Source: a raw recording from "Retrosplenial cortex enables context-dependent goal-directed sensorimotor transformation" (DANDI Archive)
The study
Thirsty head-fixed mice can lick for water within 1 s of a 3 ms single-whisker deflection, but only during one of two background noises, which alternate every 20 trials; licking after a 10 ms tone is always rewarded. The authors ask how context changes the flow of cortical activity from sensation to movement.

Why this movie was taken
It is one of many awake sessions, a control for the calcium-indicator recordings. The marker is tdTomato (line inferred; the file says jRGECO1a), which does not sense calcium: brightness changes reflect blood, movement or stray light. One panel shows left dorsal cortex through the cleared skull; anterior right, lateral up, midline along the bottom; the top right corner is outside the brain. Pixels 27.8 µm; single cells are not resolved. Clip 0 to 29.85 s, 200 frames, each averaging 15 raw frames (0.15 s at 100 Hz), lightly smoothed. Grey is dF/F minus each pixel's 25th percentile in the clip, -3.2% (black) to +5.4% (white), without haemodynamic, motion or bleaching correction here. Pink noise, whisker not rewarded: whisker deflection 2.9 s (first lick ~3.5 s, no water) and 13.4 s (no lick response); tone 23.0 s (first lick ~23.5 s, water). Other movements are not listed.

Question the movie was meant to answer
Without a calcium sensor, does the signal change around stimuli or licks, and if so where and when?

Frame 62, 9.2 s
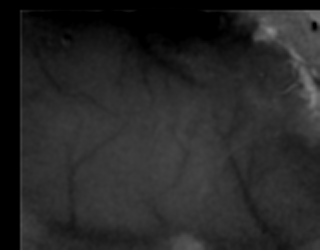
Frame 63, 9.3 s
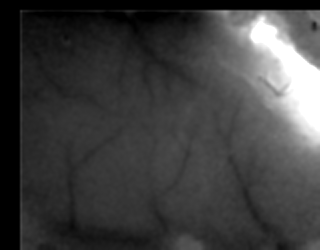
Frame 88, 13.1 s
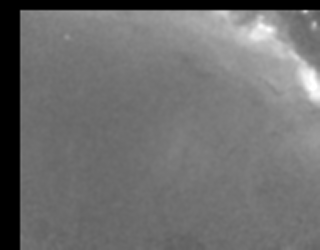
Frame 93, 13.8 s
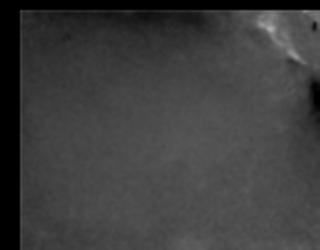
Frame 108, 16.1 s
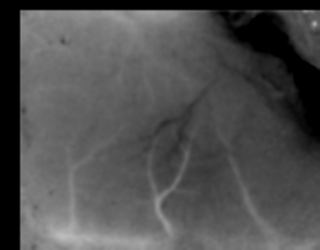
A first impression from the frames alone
Probable arteries darken while the neighbouring vein brightens, in three separate episodes. Frames: the lateral tree turns dark while the central medial vein is bright at about 6.3 s and 16.1 s, and faintly at 23.9 to 24.3 s. The episodes follow a lick, no lick and a rewarded lick. Known: dilating arteries hold more haemoglobin and absorb light, while better-oxygenated or emptier veins absorb less. Inference: a stereotyped, brain-wide artery-vein sequence tied to arousal or body effort, seen by a non-sensor fluorophore. One uniform light change would not readily give opposite signs side by side. Caveat: the tree faded in 0.15 to 0.3 s near 7.1 and 16.5 s, fast for vessel walls, and the vein flipped sign within 0.3 s around 5.8 to 6.2 s.

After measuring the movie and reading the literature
Brain arteries darken while neighbouring veins brighten
In a mouse whose brain glows with a protein that cannot sense nerve activity, a branching vessel that is probably an artery darkened for a second or more in two of three suspected episodes while at least one neighbouring vein was bright, most likely because changing blood volume and oxygen altered the light getting through.

The marker does not sense calcium, so vessels can change brightness only through blood, movement or light. The tests that would name the vessels and the cause (angiography, a second wavelength, breathing or pupil) cannot be run here.

A lateral branching tree turned dark beside a bright central vein in two of three proposed episodes. Near 16 s, after a whisker trial without a lick, the tree fell to -0.48% while veins averaged +0.9%, then +1.2%. Near 6.3 s it fell by 0.40 to 0.49%, but only the central vein was clearly bright. Both dips exceeded all 400 random placements of the same shape. After the rewarded lick the tree was marginal, so I do not count that episode.

Tree and veins were opposed over the clip (r = -0.53; -0.76 without global brightness), even with both episodes left out (-0.60). Removing each vessel's local surroundings leaves opposition in all four vein segments, weakest in the posterior vein (-0.37). Sideways movement is too small: 0.007 and 0.049 against dips of 0.44 and 0.48. Focus change was not directly tested. Division and offset per pixel cannot create opposite time courses, but display clipping did create some of the fast fades.

A regular artery-then-vein delay failed its test. Veins followed by 0.60 to 0.75 s at 16 s, but in the earlier episode the central vein gave 1.35 s and the other veins no consistent delay; the other movies gave 1.35 and 0.30 s.

The same tree, transferred unchanged to another session of this mouse, darkened once after a rewarded lick. A second mouse showed it once after an unrewarded lick (p = 0.0025), on a path chosen from that episode. A third mouse, without licks, did not show it. That is three of four tdTomato movies and two of three mice; calcium movies were not testable.

I give 80% to ordinary haemoglobin absorption: more blood in a probable artery, with draining veins better oxygenated or emptier. This mechanism and the vessel names are inferred. A brain-wide or arousal-linked sequence is not shown.

The source paper passages I read describe no vessel sequence. The nearest paper, PMC11931294, already reports opposite arterial and draining-vein blood changes at locomotion, and PMC12119086 documents blood-driven changes in GFP. What is left is a small new example in a tdTomato control, and a caution that one shared correction signal may have the wrong sign on some vessels (inference).

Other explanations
Stray light or global gain (about 7% as main cause; likely contributes to veins). For: veins follow global brightness (r = 0.67), the posterior vein its own flanks (0.89). Against: tree-global r = 0.05, and tree-vein opposition survives local-flank regression in 4 of 4 vein segments (-0.37 to -0.74).
Lateral movement (about 4%). For: motion dipoles near 15.3 s. Against: tree-averaged odd (sideways) component at most 0.007 in A and 0.049 in B, against dips of 0.44 and 0.48; in the trunk alone the odd value reached about 0.13.
Focus or tilt (about 4%). Not directly tested, as raw F0 is absent. Against: opposite signs in interleaved vessels (inference).
Skull mark or vein (about 5%). Vessel identity is untested. Against: branching, return from dark to slightly bright (+0.1 to +0.25 in the trunk at 7.8-8.7 s), and transfer to another session.
Pressure-driven venous emptying instead of oxygenation: a physiological variant, not excluded. Early vein rise in B fits; the venous dip at 15.0 s in the other PB196 session does not fit simply.
Processing: the authors' F0 division is a positive per-pixel scale and percentile subtraction a per-pixel offset, so neither can make one pixel rise while its neighbour falls over time. They do set the zero, so 'dark' and 'bright' are relative. Averaging 15 frames could alias heartbeat but not easily make second-long dips (inference). Clipping did create false fades. The excerpt holds only 3 trials, so frequency cannot be estimated. The 2D projection cannot separate surface vessels from tissue below.

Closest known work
Nearest: PMC11931294 (opened). Awake mice, multi-wavelength reflectance, 2343 locomotion events in 40 mice: arterial HbT rises while large draining-vein HbT first falls. Same: probable artery and midline-draining vein in opposite directions. Differs: there the vein fall comes first and is measured as HbT; here one fluorescence wavelength, a licking task, a handful of episodes. Left as new: only that the opposition is visible in a tdTomato control movie of this task.
PMC12119086 (opened): GFP signals change by haemodynamic occlusion in two-photon and widefield, and follow vessel area. No artery-versus-vein map in passages read.
PMC4922613 (opened): global pupil-linked haemodynamics at 530 nm; notes different fitted weights for vessels and nearby pixels. No signed artery-vein sequence in passages read.
PMC6893036 (opened): locomotion raises cerebral oxygenation, partly through respiration. Supports possible venous brightening; not a fluorescence result.

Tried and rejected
Rejected: the third episode; a stereotyped 0.6-0.75 s lag, which held only in B (the earlier whole-window value of 0.60 s left out episode A); 'brain-wide'; the fast fade as vessel physiology. Tests: partial correlation on global and local brightness, episode exclusion, circular shifts, odd/even profiles, 400 random placements, registration to another session, blind search. Lag maps are dominated by high-pass halos beside veins and were not used as evidence.

